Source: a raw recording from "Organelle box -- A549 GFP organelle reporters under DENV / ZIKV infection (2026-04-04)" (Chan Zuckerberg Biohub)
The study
Live human A549 lung adenocarcinoma cells, each well carrying one GFP-tagged organelle marker, are imaged in 3D every 6 h under three conditions, one well each for this marker: uninfected, Dengue virus and Zika virus. The collection allows organelles to be compared across conditions.

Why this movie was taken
It is one of nine fields from the Dengue virus well (D5) of the PEX3 line, not chosen for what it shows. Left: GFP-tagged PEX3, a peroxisome marker, as the archive's maximum projection, which may not span the cells' whole depth; shown at reduced size with gamma 0.7 and fixed contrast, so the brightest parts can saturate. Right: label-free phase of the same field, one plane, reconstructed from brightfield. 0.352 µm per pixel. Five frames, at 0, 6, 12, 18 and 24 h after the first. Filming began a few hours after virus was added; the exact delay and dose are not given. No channel reports which cells are infected. Cells can move, divide or detach unseen between frames. Bleaching, drift and focus are not corrected. Fields of one well may overlap and are not independent replicates. Uninfected (D4) and Zika (D6) movies share the layout and contrast.

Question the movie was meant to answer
Do the distribution or brightness of the peroxisome marker, or the number and shape of the cells, change over 24 h in the Dengue virus well, and if so, how?

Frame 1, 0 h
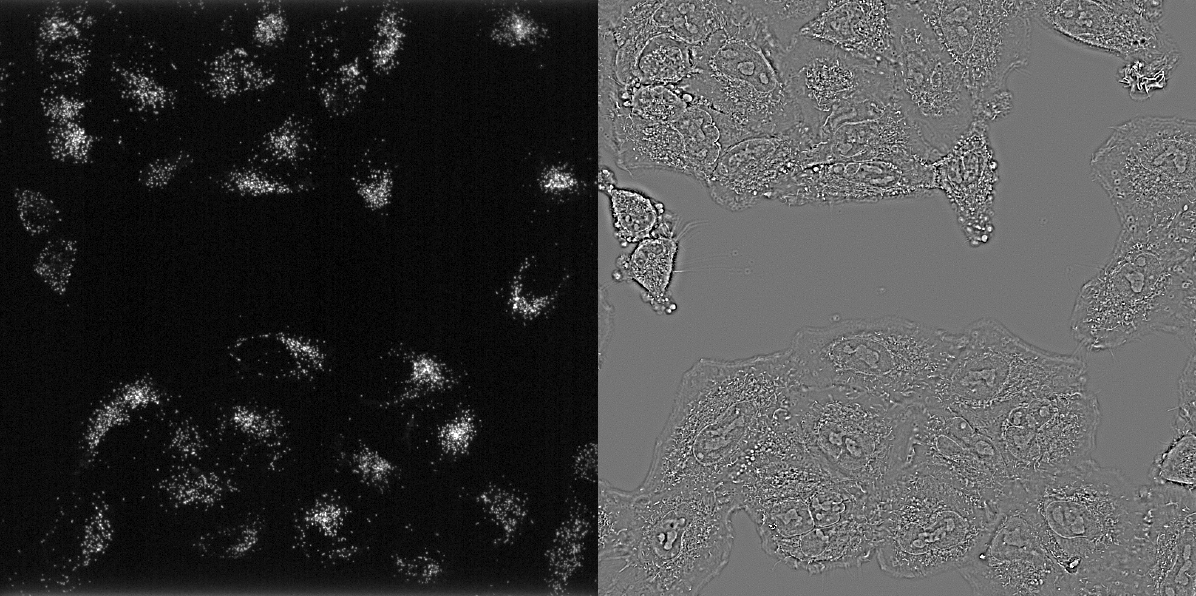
These A549 lung epithelial cells carry GFP on PEX3, a peroxisomal membrane protein that docks PEX19 and helps insert new membrane proteins, so each punctum is probably one peroxisome or a tight group. Peroxisomes oxidise very-long-chain fatty acids, make ether lipids and handle hydrogen peroxide; they travel along microtubules and also host MAVS, which relays antiviral RNA sensing. In other work, the Dengue capsid protein binds PEX19 and infected cells lose peroxisomes, so the experiment asks whether this population thins, dims or relocates, and whether cells die.

At this first time point, a few hours after virus was added, most cells look healthy: they lie flat in cohesive islands with broad lamellae, intact nuclei and clear nucleoli, leaving open substrate between them. Their peroxisomes are numerous and discrete, gathered mostly to one side of the nucleus, probably around the microtubule-organising centre, with some scattered outward or curving around the nucleus. Marker level and crowding already vary between cells. Two compact, blebbed cells at the edge of the gap hold sparser, dimmer puncta and trail thin fibres, suggesting retraction or stress. That could be early infection, poor attachment or ordinary variation; nothing here identifies infected cells, so this frame serves as the baseline.

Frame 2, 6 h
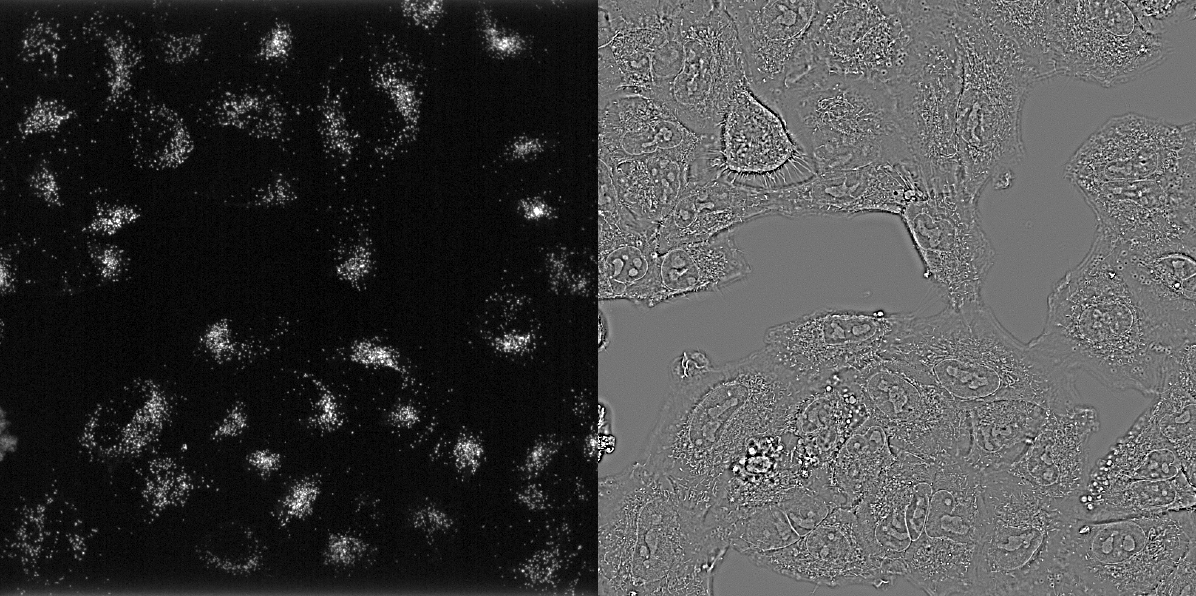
The A549 islands are still growing and moving, and their peroxisomes show no general loss. The cell that hung into the gap now joins the upper island to the lower one, and the smooth, concave free edges beside it suggest actomyosin tension. Open substrate has fallen from about 28% of the field to 16%. The lower island holds more, smaller cells, probably from division, though immigration could contribute.

Peroxisomes remain discrete and mostly beside nuclei, with brightness similar to before and somewhat tighter fields. At this stage, heavy Dengue-driven depletion is not evident, but infected cells cannot be picked out.

Damage is local. A cluster of refractile vesicles within the lower island is probably the remains of a dead cell, perhaps engulfed, but an ordinary field of peroxisomes lies directly against it, much as it did there at 0 h, so a living cell probably lies beneath or beside it. A neighbour also carries refractile vesicles around its nucleus and keeps a normal cluster. One upper cell has contracted onto retraction fibres yet keeps abundant peroxisomes, so retraction alone does not mean their loss. Flat cells with denser puncta now occupy the area of the two blebbed cells, which either respread or were replaced; their earlier shape may not have signalled lasting injury.

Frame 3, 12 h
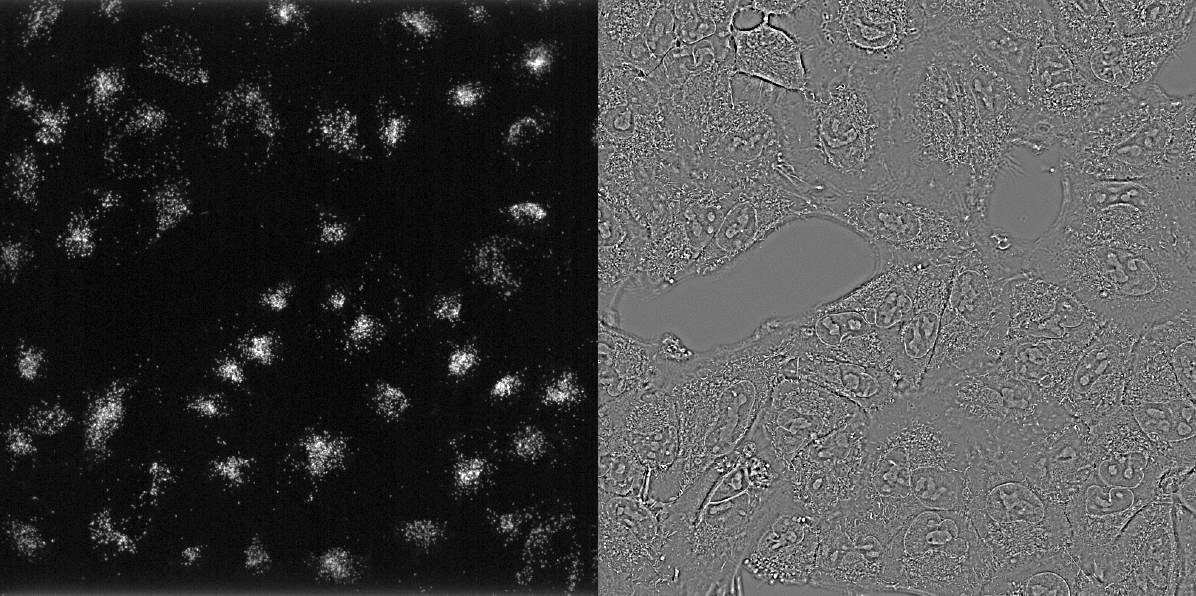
The A549 population is still expanding and closing its open substrate, with no sign of spreading death. The islands have merged into a nearly continuous sheet around two main smooth-edged gaps, probably shrinking through crawling and edge tension; only about 6% of the field is still open. More and smaller cells now pack the lower sheet, many with their own compact peroxisome cluster; neighbouring pairs of similar clusters are probably recent sisters, which would inherit roughly half the peroxisomes each, although migration also adds cells.

The PEX3 puncta remain discrete and similarly bright. Their clusters have tightened since the start: half of a typical cell's marker now lies within about 3.3 µm of the cluster's centre, against 4.1 µm at 0 h, though part of this shift was already present at 6 h. That fits smaller, crowded cells drawing peroxisomes toward the microtubule-organising centre; a viral effect is possible but not needed. Smaller clusters therefore do not by themselves show Dengue-driven loss, and some cells still hold large fields.

One upper cell, probably the one contracted at 6 h, is still drawn in on retraction fibres, now beside a small hole, and shows only sparse puncta. It may have lost peroxisomes, or its raised body may hold some outside the imaged depth. Near the earlier refractile remains, a narrow, vesicle-bearing cell lies by sparse, irregularly strung puncta, which may mean local stress or simply an elongated shape.

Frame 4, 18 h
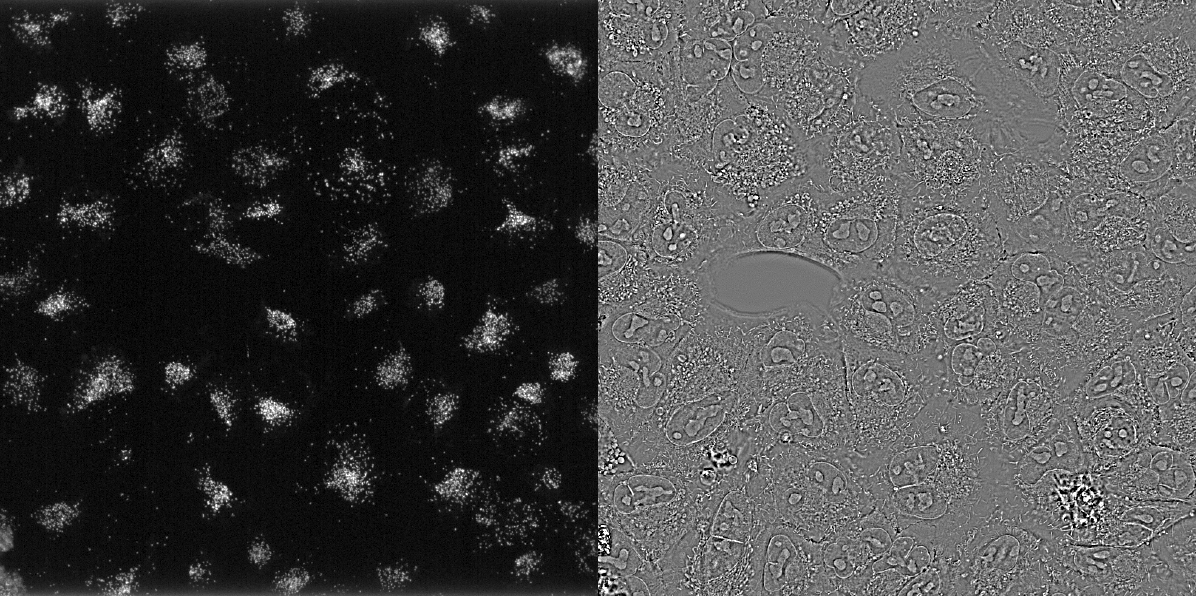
The A549 cells have nearly completed their sheet: the rounder gap is covered and the longer one has shrunk to an oval about 43 by 17 µm, probably through crawling and edge tension. A broad, smooth lamella in the upper sheet shows some cells still spreading.

Peroxisomes remain abundant, with no field-wide loss and unchanged puncta brightness. Individual clusters vary, some round and some loose or irregular, but as a population they stay about as compact as at 12 h. The tightening therefore persists as the sheet fills, as expected if smaller, crowded cells hold their peroxisomes closer to the nucleus.

One upper cell carries coarse, well-separated puncta scattered around a central cluster that overlies a mass of granules. These may be enlarged or clumped peroxisomes, or autofluorescent lysosomes, and one cell cannot implicate Dengue. Another upper cell is packed with refractile granules, perhaps lipid droplets or lysosomes, yet keeps an ordinary peroxisome field.

A new strongly refractile, vesicular body in the lower sheet lies between a dense peroxisome cluster and dim, dispersed puncta, and is probably a dying cell or its remains. Refractile debris at the sheet's lower corner gives a hazy, non-punctate signal, probably autofluorescence. Death is still scattered, with an unknown cause.

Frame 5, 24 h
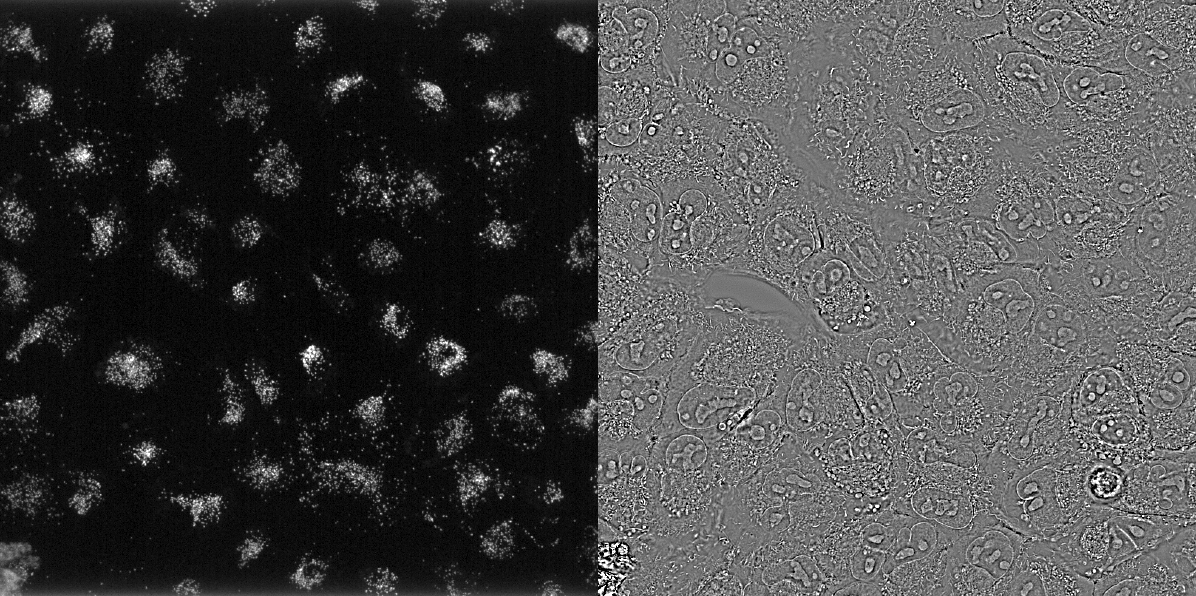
The A549 cells have almost sealed their sheet by 24 h: the last oval gap has narrowed to a slit about 29 by 7 µm, probably through continued crawling and edge tension. The peroxisomes persist throughout, without general loss or a consistent dimming of PEX3. Rounded, elongated and diffuse fields coexist, and one cluster now surrounds a dark centre, perhaps displaced by another organelle. Cluster compactness is much as at 12 and 18 h, so arrangement varies cell by cell with no further shared change. One cell in the upper sheet stands out with a few large, very bright puncta, which may be clumped or enlarged peroxisomes or autofluorescent lysosomes. A compact, vesicle-bearing cell beside the slit keeps a small cluster.

The vesicular body in the lower sheet has probably condensed into the small refractile sphere now there, which has no clear matching puncta, as expected of a late dying cell or engulfed remains. More of the debris at the sheet's lower corner is now in view, still with a hazy signal, possibly autofluorescence.

Growth thus outweighs scattered death over the day, as it does in uninfected fields from the neighbouring well. Dengue may have infected few cells or act later, or may impair peroxisomes without removing PEX3.

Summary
PEX3 sits in the peroxisomal membrane and helps insert other membrane proteins, so its puncta report peroxisomes, which probably gather near the microtubule-organising centre. At 0 h, the A549 cells formed separate islands with discrete peroxisomes, mostly to one side of each nucleus. By 6 h the islands had begun to join, and by 12 h more, smaller cells formed a sheet around two main smooth-edged gaps. One gap was covered by 18 h, and the other was a slit by 24 h; open substrate fell from about 28% of the field to under 1%. Division, crawling and edge tension probably drove this closure, though no division was caught. Peroxisome fields tightened over the first 6–12 h and then stayed compact. Apparent death stayed local: refractile vesicles at 6 h, a vesicular body at 18 h and a small sphere at 24 h, probably its condensed remains. In other work, infected cells lose peroxisomes and Dengue capsid binds PEX19, although Zika capsid depletes peroxisomes even without that binding (PMC8874546). No general loss was visible here.

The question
The movie answers partly. Cell number clearly rose: peroxisome fields increased from about 35 at 0 h to 60–65 at 24 h, and cells became smaller and more closely packed. Three uninfected fields rose similarly, from 22–34 to 51–53, so growth was not obviously held back. Peroxisome arrangement changed: the radius holding half of a cell's marker fell from about 4.1 µm at 0 h to 3.3 µm at 12 h, then held near 3.5 µm at 18 and 24 h. Puncta brightness showed no consistent change. Marker per field fell by roughly a sixth, which dividing cells could explain and which two of the three uninfected fields also showed. Saturation, focus and bleaching could hide small shifts. Whether Dengue caused any of this is not answered: infected cells are unmarked, there is one well per condition, and a day may be short. Zika-infected astrocytes had lost 60–70% of their peroxisomes by 48 h in other work (PMC6678468).

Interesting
Peroxisome fields tightened in all three Dengue-well fields examined, from a median of 4.0–4.4 µm to 3.2–3.5 µm over 24 h. Two of three uninfected fields changed little, and the third ended at 3.4 µm. Denser packing in some Dengue fields could explain this, as could a viral effect on microtubules or motors. Confidence is low to moderate, since fields of one well are not independent. Density-matched replicate wells with centrosome and Dengue NS3 labels would test it.

One upper cell at 18 h carries coarse, separated puncta, and another cell at 24 h holds a few large, very bright ones. They could be enlarged or clumped peroxisomes, perhaps from failed fission, or autofluorescent lysosomes. Fairly coarse puncta also occur in an uninfected field, so they are not specific to the Dengue well. Staining for PMP70, catalase and LAMP1, plus NS3 or double-stranded RNA, would separate these and show whether the cells are infected.

At 24 h one peroxisome cluster encircles a dark centre. A Golgi, vacuole or viral replication compartment might exclude peroxisomes there, but so might a chance arrangement in projection. Confidence is low. Optical sections with Golgi, centrosome and NS3 labels, scored across many cells and conditions, would tell.

